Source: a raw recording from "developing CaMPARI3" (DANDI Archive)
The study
CaMPARI is a fluorescent calcium sensor that violet light converts permanently from green to red while calcium is high. Its fluorescence also dims reversibly when it binds calcium, opposite in sign to GCaMP. The authors expressed CaMPARI1 and candidate variants in mice with viral vectors and compared them by two-photon imaging of the living visual cortex.

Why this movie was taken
It is one recording of many in that comparison. Mouse phpV18-2 (P60, sex unknown) received variant 18 by retro-orbital injection of a PHP.N-capsid virus. Imaging was at 950 nm, 150 µm deep by the recording's name, during visual stimulation of unstored type and timing. Left: fluorescence; active neurons should darken. Right: same area, fall below each pixel's 85th percentile in noise units (1 black, 11 white), so dimming looks white; flickering mottle is noise, and movement, bleaching, stray light or vessel shadows can also show. The clip runs 0 to 59.6 s in 150 frames, 0.4 s apart, each averaging 12 raw frames and smoothed in time and space. It is a 172 × 172 px crop of a 512 × 512 field, placed using the authors' traces, so not a random sample. No motion or bleaching correction; scale not recorded; orientation uncertain.

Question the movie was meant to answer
Does the variant's fluorescence change in cortical cells during visual stimulation, and if so where and when?

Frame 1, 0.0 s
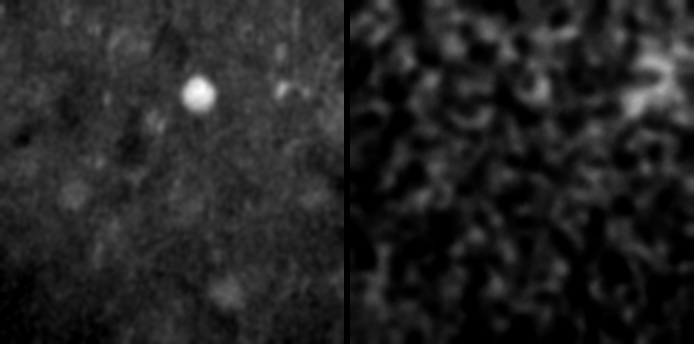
These are probably layer 2/3 neurons of the mouse visual cortex, given the 150 µm depth, with their cell bodies set in a felt of dendrites and axons. When a neuron fires, calcium enters through voltage-gated channels and binds CaMPARI variant 18, which should dim, then recover as pumps and exchangers clear the calcium and the sensor releases it. Imaging at 950 nm reads this reversible dimming; permanent conversion would need violet light. The experiment asks whether visually driven activity produces dimming in particular cells.

Expression is uneven: one compact cell body is very bright, a few others are barely above the diffuse neuropil, and short bright pieces are probably neurites crossing the plane. One of these, a curved process, runs along the flank of a hazy cell body. The bright cell may carry many vector copies or hold little calcium, but its filled, round outline could also mean an overloaded, unhealthy cell. Dark gaps are probably vessels or unlabelled cell bodies.

Most tissue starts slightly below its bright reference level, in a speckle that is partly noise because the first frame is less smoothed. A curved patch around the bright neurites is clearly lower, which could be calcium in those processes and nearby neuropil. One flank of the brightest cell is also lower; such a one-sided crescent fits slight tissue movement better than a whole-cell calcium rise. One frame cannot show that either is a response.

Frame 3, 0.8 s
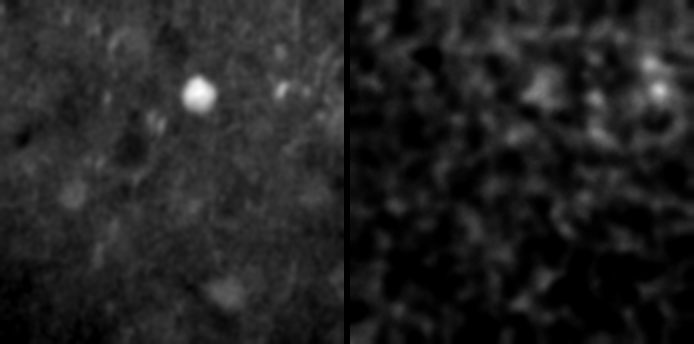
The neuropil beside the bright neurites has partly returned toward its bright reference level, while the field as a whole stays as dim as before, so this does not yet look like a visually driven calcium response. The broad curved deficit of the first frame shrinks over 0.8 s to two compact spots, one of them over the dimmer bright neurite spot, which itself loses a little more brightness. Calcium clearing from most of the processes while a few stay loaded could do this, but so could thin neurites moving slightly in depth.

Movement is not obvious, however. The tissue shows no measurable sideways shift, and the central dark gap keeps its depth and size. Neurite activity and a small depth change therefore both remain open.

The brightest neuron's one-sided crescent has spread into a weak patch over more of the cell body, so a small calcium rise there is less easily dismissed than I suggested. The cell itself loses only about one percent of its brightness, though, and bright edges exaggerate small shifts. The fainter cell bodies show no clear response.

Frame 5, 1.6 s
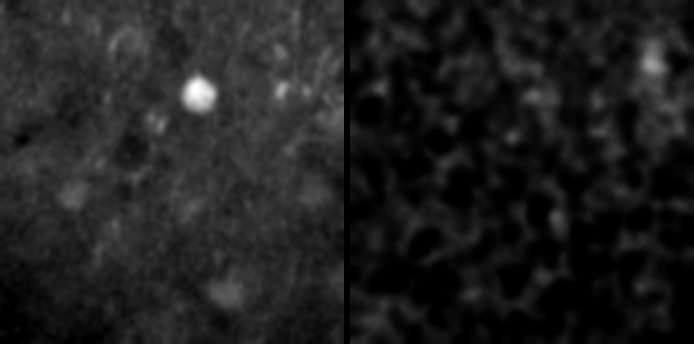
The tissue as a whole is brightening slightly toward its presumably low-calcium state, with no new dimming in any cell body. The two spots beside the bright neurites part ways: the one lying over a small bright process fades over 0.8 s, while its neighbour weakens less and is now the strongest deficit left. The weak patch on the brightest neuron fades over the same interval, leaving a remnant mainly toward one flank.

Pumps and exchangers clearing calcium after activity that began before the clip could produce such a gradual recovery. The neuron and the general field both gain only about one percent, so a shared cause, such as diffuse neuropil calcium or less absorption by blood above the plane, is likely for that part. The dimmer bright neurite spot gains about seven percent, far more than the field, so it has its own recovery: calcium clearance, or a thin process returning into focus. No sideways displacement accompanies it.

The lingering spot could be a process still holding calcium. The fainter cell bodies stay near reference, so they give no sign of a visual response yet.

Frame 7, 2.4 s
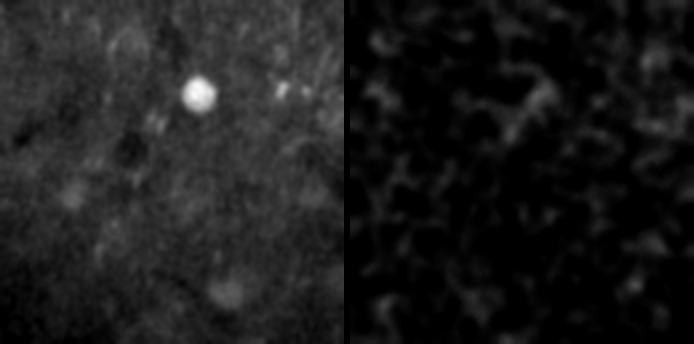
The neurites and neuropil continue their return to the bright, presumably low-calcium state, and the brightest neuron does not lose brightness while they do. The lingering spot beside the bright neurites fades steadily over 0.8 s to nearly the level of the surrounding mottle, and the dimmer bright neurite spot gains a further few percent, as either calcium clearance or a process coming back into focus would predict.

Over the brightest neuron, the weak deficit strengthens a little and joins a neighbouring patch into a band that runs past the cell's outline into adjacent neuropil. Calcium in the soma and a proximal dendrite could make such a shape, but no matching dendrite is visible and the cell body's total brightness is steady. Its centre has moved by about a hundredth of its width since the start, enough to draw a faint band along the edge of so bright a cell. Noise or this slight displacement is therefore the better explanation.

The fainter cell bodies still show no convincing response.

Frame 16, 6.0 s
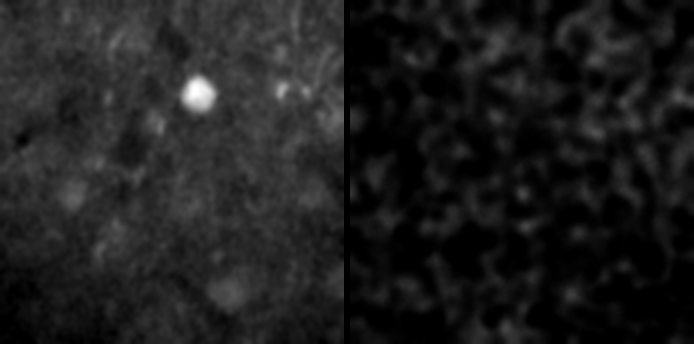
The neuropil briefly reaches its bright state and then dims again over much of the field, the first widespread fall in the clip. Brightness peaks at about 4.8 s and drops by roughly two percent by 6.0 s, as a diffuse, patchy deficit that is broadest around the bright neurites; the dimmer bright neurite spot falls most. In mouse visual cortex, moving gratings drive neuropil calcium more reliably than cell bodies (PMC5519560), so axons and dendrites responding together could look like this. So could blood: gratings also lower the fluorescence of calcium-insensitive GFP in this layer (PMC12119086). The brightest neuron hardly joins in, which argues against a simple drop in illumination, and the tissue does not shift sideways.

The brightest neuron earlier gave a hint of somatic dimming: the band that crossed its outline narrows by 3.2 s, becomes compact near one side of the soma at 3.6 to 4.0 s and is gone by 4.8 s. The cell's brightness changes by only about one percent, no more than its ordinary fluctuation, so this is not good evidence of calcium.

No faint cell body shows a matching outline. With stimulus timing unknown, the widespread fall cannot yet be called a visual response.

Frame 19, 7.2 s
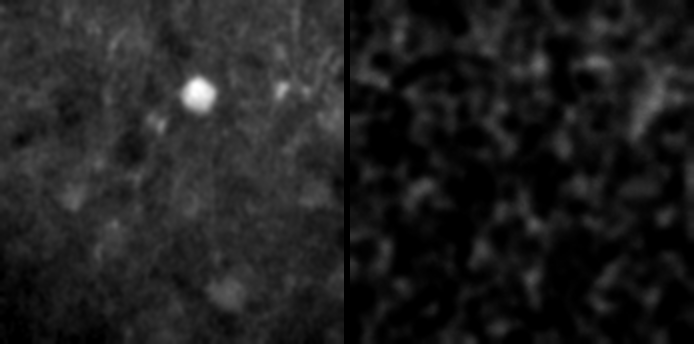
The diffuse neuropil deficit breaks up into scattered patches, while one coherent deficit forms at the bright neurites. It is faint at 6.8 s and by 7.2 s is an oblique streak crossing the dimmer of the two bright spots, which has lost about five percent of its brightness since 6.0 s while its brighter partner holds steady. Calcium entering a dendrite or axon segment could dim one process and spare its neighbour like this. But the same spot also changed at the start of the clip, and thin processes lose signal easily when they slip out of focus.

Movement is not evident elsewhere: the dark gaps keep their depth within noise and the tissue shows no measurable sideways shift, so any slip must be small or local. The field as a whole stays at the dim level it reached near 6 s. The brightest neuron stays near its reference level, so whatever affects the neurites does not visibly raise its somatic calcium.

One faint cell body, on the side away from the neurites, acquires a weak deficit over the same interval. It is hardly above the mottle, so it is only a candidate to follow.

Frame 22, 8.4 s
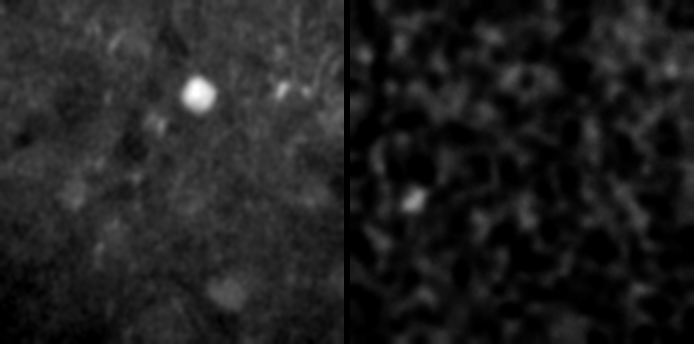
One faint cell body, the candidate from the last note, gives the strongest local dimming in the field, as calcium entering it during spiking would produce. Its deficit is a loose band at 7.6 s, then contracts into a compact spot at 8.0 s that persists at 8.4 s, and the cell has lost about a fifth of its excess brightness over the neuropil. The spot is narrower than the soma, however, sits toward one flank and spills past the cell's edge, and it is only a little stronger than the random excursions of this recording. A small dip in part of the soma, or in a process beside it, is as good a reading as a whole-cell response.

The neurites meanwhile recover: their streak holds at 7.6 s, thins into a bent remnant by 8.0 s and breaks up by 8.4 s, as the dimmer bright spot regains its brightness. That fits calcium clearance in a thin process or a small return in depth. The field as a whole is still dim, and the brightest neuron stays steady.

Without stimulus timing, the faint cell's dimming cannot be called visually driven.

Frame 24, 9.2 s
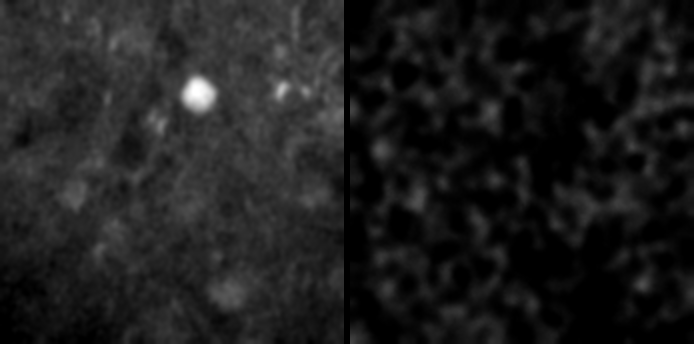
The faint cell body begins to recover, as it would if calcium entered during a short burst of spikes and was then pumped out. Its compact deficit persists, slightly weaker and more drawn out, at 8.8 s and drops to a weak patch by 9.2 s, by when the cell has regained about a third of what it lost. The dip has therefore already lasted about two seconds, with smoothing blurring its true onset and decay. Its single rise and fall keeps it a candidate for activity, though a marginal one.

Movement gets no direct support: the central dark gap keeps its depth, and the tissue shows neither a sideways shift nor a measurable change in sharpness. The brighter neurite spot gains a few percent, continuing its recovery.

Much of the neuropil around and beyond the brightest neuron returns to its bright reference level, leaving a weak, net-like deficit below the bright neurites. That pattern is barely above noise, and no other cell body shows a convincing response.

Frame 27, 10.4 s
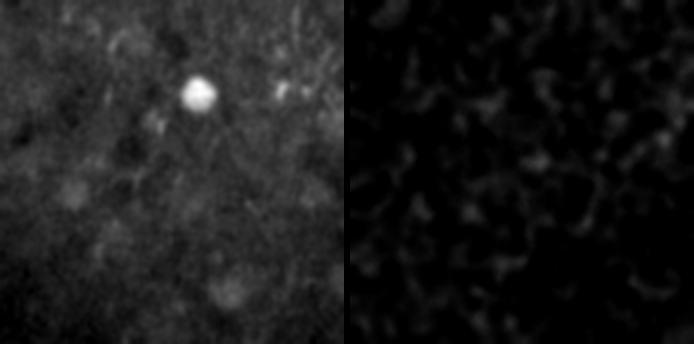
The neuropil and most cell bodies return toward their bright, presumably low-calcium state, so this interval looks like recovery rather than a new response. The field as a whole brightens by one to two percent, ending the dim spell that began near 5.6 s. The net-like deficit below the bright neurites still forms a branching strip at 9.6 s, breaks into pieces by 10.0 s and leaves only weak spots at 10.4 s. Pumps and exchangers clearing calcium from many processes could cause this, and so could blood vessels above the plane narrowing again; the tissue shows no shift or sharpening that would favour a change of focus.

The faint cell that dimmed around 8 s keeps only a small deficit at one flank, no stronger than the mottle. It has regained nearly two thirds of its lost brightness and does not dim again, so its candidate event stays single and lasts about two and a half seconds at half depth.

The brightest neuron gains a faint hooked deficit along one edge from 10.0 s, which fits a slight shift of its bright outline better than calcium filling its soma.

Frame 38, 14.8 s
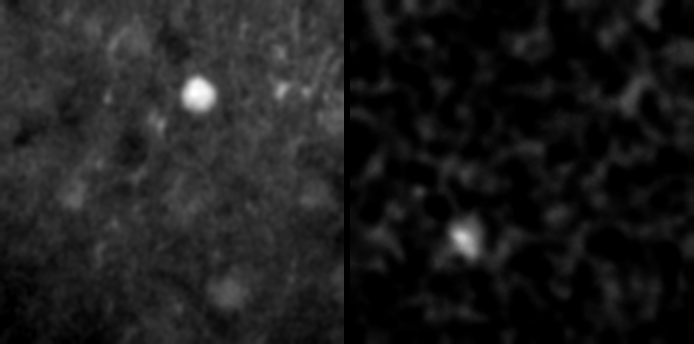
One faint cell body abruptly dims at the end of this interval, the clearest candidate yet for calcium filling a soma. From 11.2 to 13.2 s most of the tissue sits near its bright, presumably low-calcium state, and at 14.0 s this cell is still hardly above the mottle. The fall is under way at 14.4 s, and by 14.8 s it has lost nearly half of its excess brightness over the neuropil. It carries a compact, soma-sized deficit, far stronger than anything else in the field. A burst of spikes opening voltage-gated calcium channels could act this fast.

Movement is a weak rival here, because the brightest neuron, the bright neurites and the central dark gap change little and the tissue does not shift. The cell had lost a little contrast since about 12.4 s, which may be early calcium entry or noise.

The cell that dimmed near 8 s dips again at 13.2 to 13.6 s, a little less deeply, so its event is no longer single, though it remains close to noise.

The neuropil acquires a faint, widespread deficit from about 14.0 s, some eight seconds after the earlier fall. Calcium activity or blood flow could each explain it. A visual trigger cannot be tested without stimulus timing.

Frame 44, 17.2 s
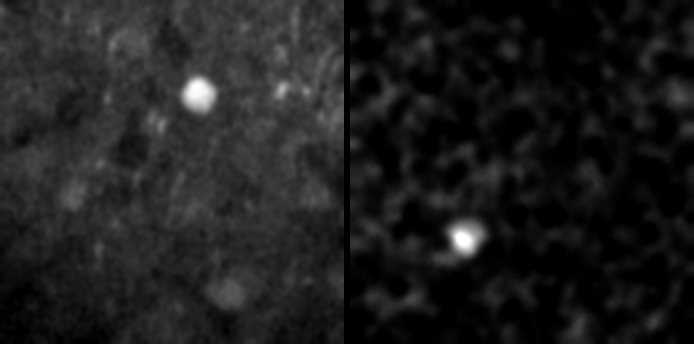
The faint cell body keeps its sensor dimmed for more than two seconds, so its calcium probably stays high for at least part of that time. The deficit strengthens quickly from 14.8 to 15.2 s, fills a soma-sized area and is deepest near 15.6 s, when the cell has lost about three quarters of its excess brightness and is sunk in the neuropil. By 17.2 s it has crept back only slightly. Continued spiking could renew calcium entry as fast as pumps remove it. Slow unbinding is an equal suspect: purified CaMPARI1 releases calcium at only about 0.29 per second (PMC6202339), though this variant's rate is unknown. The deficit map saturates at its core, but the fluorescence itself shows the same plateau.

The widespread neuropil deficit largely clears by 16.0 s while the soma stays dim, which argues against light loss or a field-wide shift as the cause. A small bright process at the soma's flank also stays visible throughout, so the cell has not simply left focus.

From 16.4 s a faint tail runs from the soma toward that process, possibly a proximal neurite loading with calcium, but it is barely above the mottle. No other cell body joins in.

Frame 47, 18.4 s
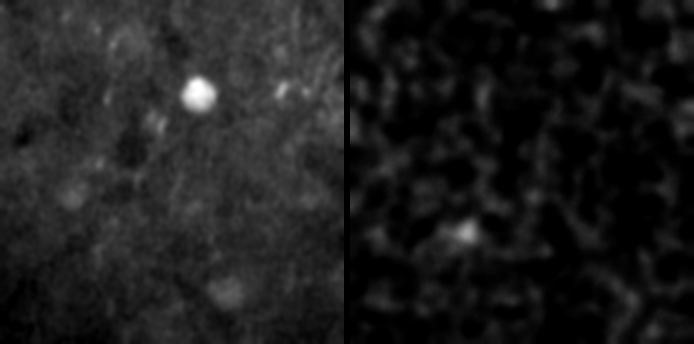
The faint cell body starts to recover, as expected when spiking stops and calcium entry no longer outpaces clearance. Its deficit keeps a strong but smaller core at 17.6 s, weakens by 18.0 s and is a much reduced remnant by 18.4 s. The cell has then regained only about half of the brightness it lost and still hardly stands out from the neuropil. The dip has lasted about four seconds at half depth, longer and far deeper than the candidate around 8 s.

The recovery so far is steady rather than abrupt, with roughly forty percent of the remaining deficit lost in 1.2 s. That pace is not much faster than calcium leaves purified CaMPARI1 (0.29 per second, PMC6202339), so the sensor's own unbinding may set much of the decay and may have stretched the plateau. Repeated calcium entry during the plateau remains possible; fluorescence alone cannot separate the two.

The remnant lies toward one flank, and the faint tail fades into the mottle, leaving neurite loading unsupported. The brightest neuron and other cell bodies show no comparable change.

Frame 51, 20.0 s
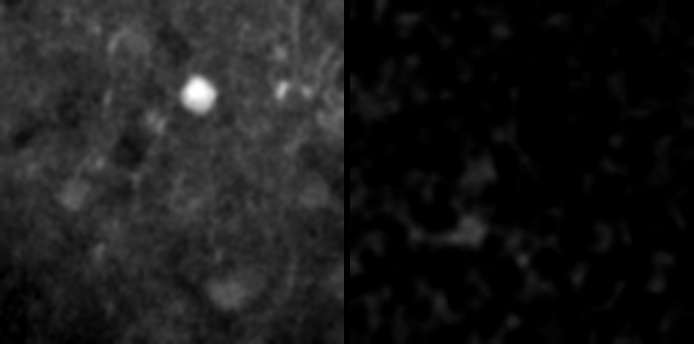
The faint cell body's recovery stalls and then resumes: it holds at about half of its lost brightness from 18.4 to 19.6 s and has regained nearly two thirds by 20.0 s. The soma's deficit barely changes through 19.2 s, then broadens and weakens, and a dim remnant is still there at 20.0 s. A few late spikes could hold it up. Residual calcium released from mitochondria or buffers, or slow unbinding from the variant, would prolong the decay, although simple unbinding should not make a pause.

A strip extends from one flank of the soma from 19.2 s and persists as the surrounding mottle fades. It points in a different direction from the earlier tail, no matching process is visible, and it is hardly above noise, so a loaded dendrite is only a possibility.

The rest of the neuropil brightens toward its low-calcium reference by one to two percent. A weak deficit appears at the edge of the central dark gap, but the tissue shows no shift or change in sharpness, so there is no sign that a focal change shapes the soma's remnant. No other cell body dims convincingly.

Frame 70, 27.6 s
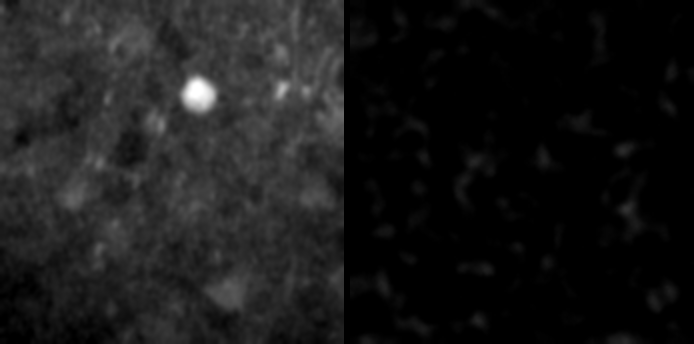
The faint cell body completes its calcium clearance: its deficit fades into the mottle by 21.2 s, and its brightness relative to the neuropil is fully back by about 22.5 s, with its outline standing out again by 24.0 s. Its sensor therefore stayed dimmed for roughly eight seconds including the slow tail. Return to baseline means the dimming was reversible, which argues against bleaching or cell damage. The strip at its flank fades too.

The field as a whole dims again from about 21.6 s, more around the bright neurites, and is mostly back by 24.0 s. Earlier falls began near 5.6 and 13.6 s, so the spacing is about eight seconds. That regularity suggests a repeating drive, and published CaMPARI recordings showed gratings for 4 s followed by 4 or 8 s of gray (PMC9871923). Neuropil calcium or vessel dilation could be what follows it.

No cell body fires a comparable event. The haze around a small bright process between the brightest neuron and the central gap loses about a quarter of its brightness at 22.4 to 23.6 s and recovers by 24.8 s, a possible local calcium rise in a neurite but close to noise. A small spot beside the recovered soma at 26.4 s is gone by 27.6 s.

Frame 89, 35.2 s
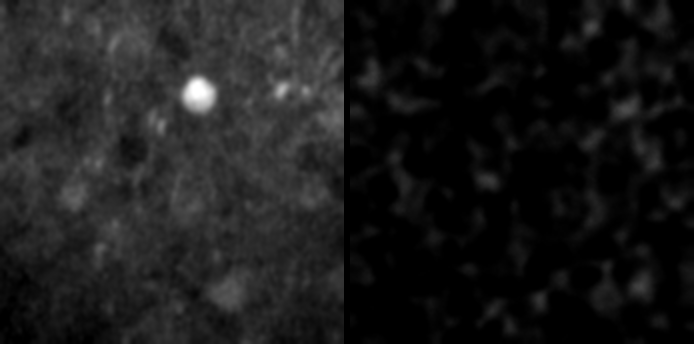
A second soma dims and recovers: the hazy cell beside the dark gap above the brightest neuron loses about two fifths of its excess brightness. Its deficit appears at about 32.0 s, is compact and centred on the cell body at 32.8 to 33.2 s, weakens by 34.0 s and is nearly gone by 35.2 s, about two seconds at half depth. The bright curved process along its flank stays bright meanwhile, so the cell briefly looks like a ring as its interior darkens. A steady process beside a dimming soma fits a calcium rise better than loss of focus. The dip is still only slightly above the recording's random excursions, so it remains a candidate.

Before this, the field dims from about 29.6 s, again eight seconds after the previous fall. It is strongest at 30.0 to 30.8 s over the bright neurites, their neuropil and a faint cell near them. Locally driven neuropil calcium or blood absorption could each do this; no sideways shift or blurring accompanies it. The patchy deficit eases and then spreads again at 32.8 s.

The brightest neuron stays largely steady, and no cell repeats the long event.

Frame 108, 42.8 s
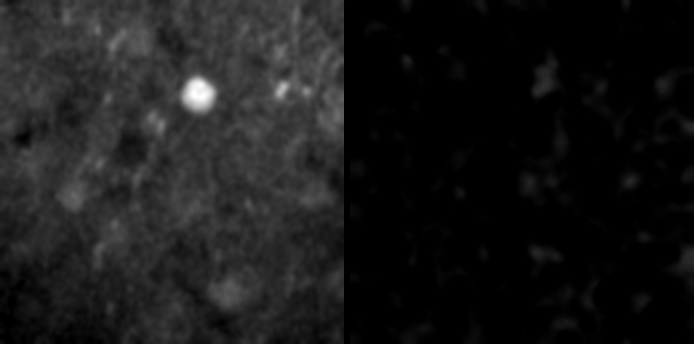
The tissue spends most of this interval near its bright, presumably low-calcium state, and no cell body repeats the long event. The patchy neuropil deficit largely clears by 36.4 s.

From about 37.6 s the field dims again, keeping the eight-second spacing of the earlier falls. At 38.4 to 38.8 s the deficit lies mainly over the neuropil around the large faint cell and toward the bright neurites. At 39.2 s a weak patch remains between the brightest neuron and the neurites, and it is gone by 40.4 s. Local calcium in axons and dendrites could do this, as could a change in blood absorption; no cell outline matches it.

The dimmer of the two bright neurite spots loses over a third of its excess brightness at about 40.8 s and recovers over the next second or so. It has dipped before, near 0.8, 7.2 and 30.4 s, so this process changes more readily than its neighbours, through calcium or slight movement.

The brightest neuron shows a faint ring of deficit around its edge at 41.6 s, which becomes a one-sided patch by 42.8 s. Calcium filling the soma should dim its interior too, so slight movement of its bright outline fits better. The hazy cell has regained its filled interior beside the steady curved process.

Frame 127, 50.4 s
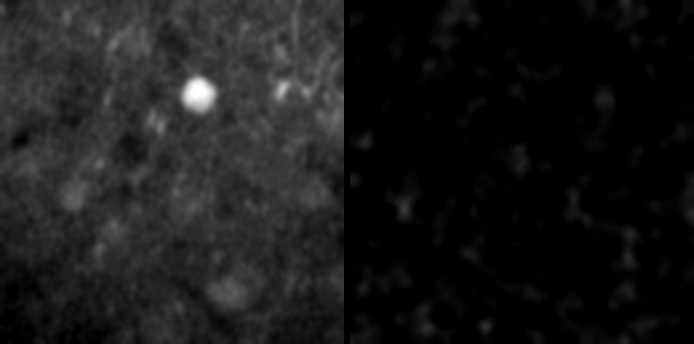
The neuropil dims across the field from about 45.6 s, eight seconds after the previous fall, and this is one of its clearest repeats. The deficit is widespread at 46.4 s, includes about two percent of the brightest neuron's signal, and has eased by 48.0 s; a weaker, off-rhythm dip follows at 49.2 s. Such regularity points to a repeating drive, but diffuse calcium and changes in blood absorption both stay possible.

The clearest local change is in a patch beside the central dark gap that is already darker than its surroundings and matches no labelled cell body. It is compact at 48.0 s, strongest at 48.4 to 49.2 s and only a faint trace by 50.4 s. The gap itself turns less dark at 48.4 s as the patch darkens, so a vessel or the gap's boundary changing position is a better reading than calcium in a dendrite or weakly labelled soma.

The bright neurites brighten near 50.4 s, without a shift of the tissue.

The brightest neuron's edge patch thins at 44.0 s and is gone by 45.2 s, without calcium evidently filling the soma. No cell body repeats the long event.

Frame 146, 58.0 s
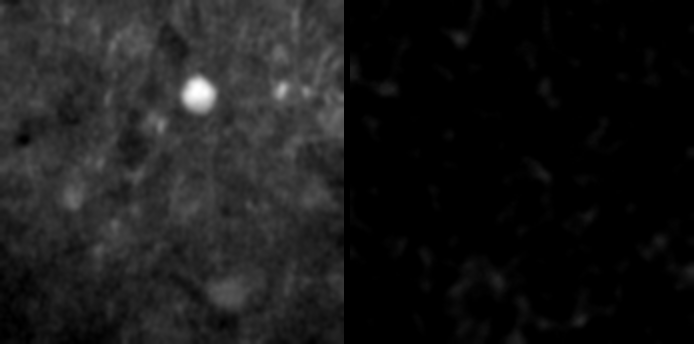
The cortical cells stay near their bright, presumably low-calcium state, and no cell body fires a burst strong enough to dim its sensor visibly. One process does change: the bright curved process along the hazy cell's flank loses over half of its excess brightness, starting near 53.2 s and deepest at 54.8 s, and largely recovers by 56.4 s before dipping again at 57.6 to 58.0 s. The soma beside it does not dim. Calcium confined to a dendrite or axon could do this, but a thin process slipping slightly in depth would look the same, and the dip is barely above the recording's random excursions. The dimmer bright neurite spot also dips near 54.4 s.

The field-wide fall expected near 53.6 s from the eight-second spacing is not evident, so that rhythm is not perfectly regular. Other weak deficits, including the incomplete ring at 58.0 s beside the large faint cell near the field's edge, change place and match no cell outline; flicker explains them better.

Because the tissue is now slightly brighter than at the start of the clip, bleaching has been slight. The long dimming of one faint cell from about 14.4 s remains the only strong somatic event, and without a repeat or stimulus timing it cannot be tied to vision.

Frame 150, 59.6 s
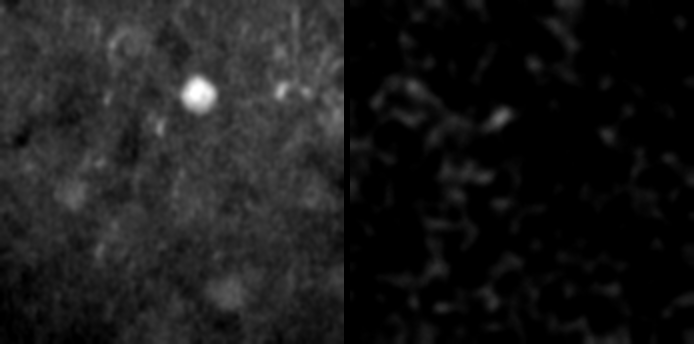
A small bright process between the brightest neuron and the central dark gap dims as the clip ends, in the place whose haze also dipped near 23 s. The tissue is near its brightest at 58.4 s. From 58.8 s a deficit grows over this process and its haze, which lose about a quarter and a third of their excess brightness by 59.6 s, while the brighter process right beside it holds steady. Calcium filling that process would act this way and spare its neighbour; a small local movement could too, and recovery cannot be seen.

A patchy, branching deficit spreads around it through the neuropil without outlining any cell body. The field as a whole falls only by about one percent, and the last frame is grainier, probably from smoothing with fewer neighbouring frames, which inflates the mottle. The curved process beside the hazy cell brightens again, so the processes do not all dim together.

The brightest neuron does not dim, and no soma repeats the long event, so a visual response of any particular cell remains undemonstrated.

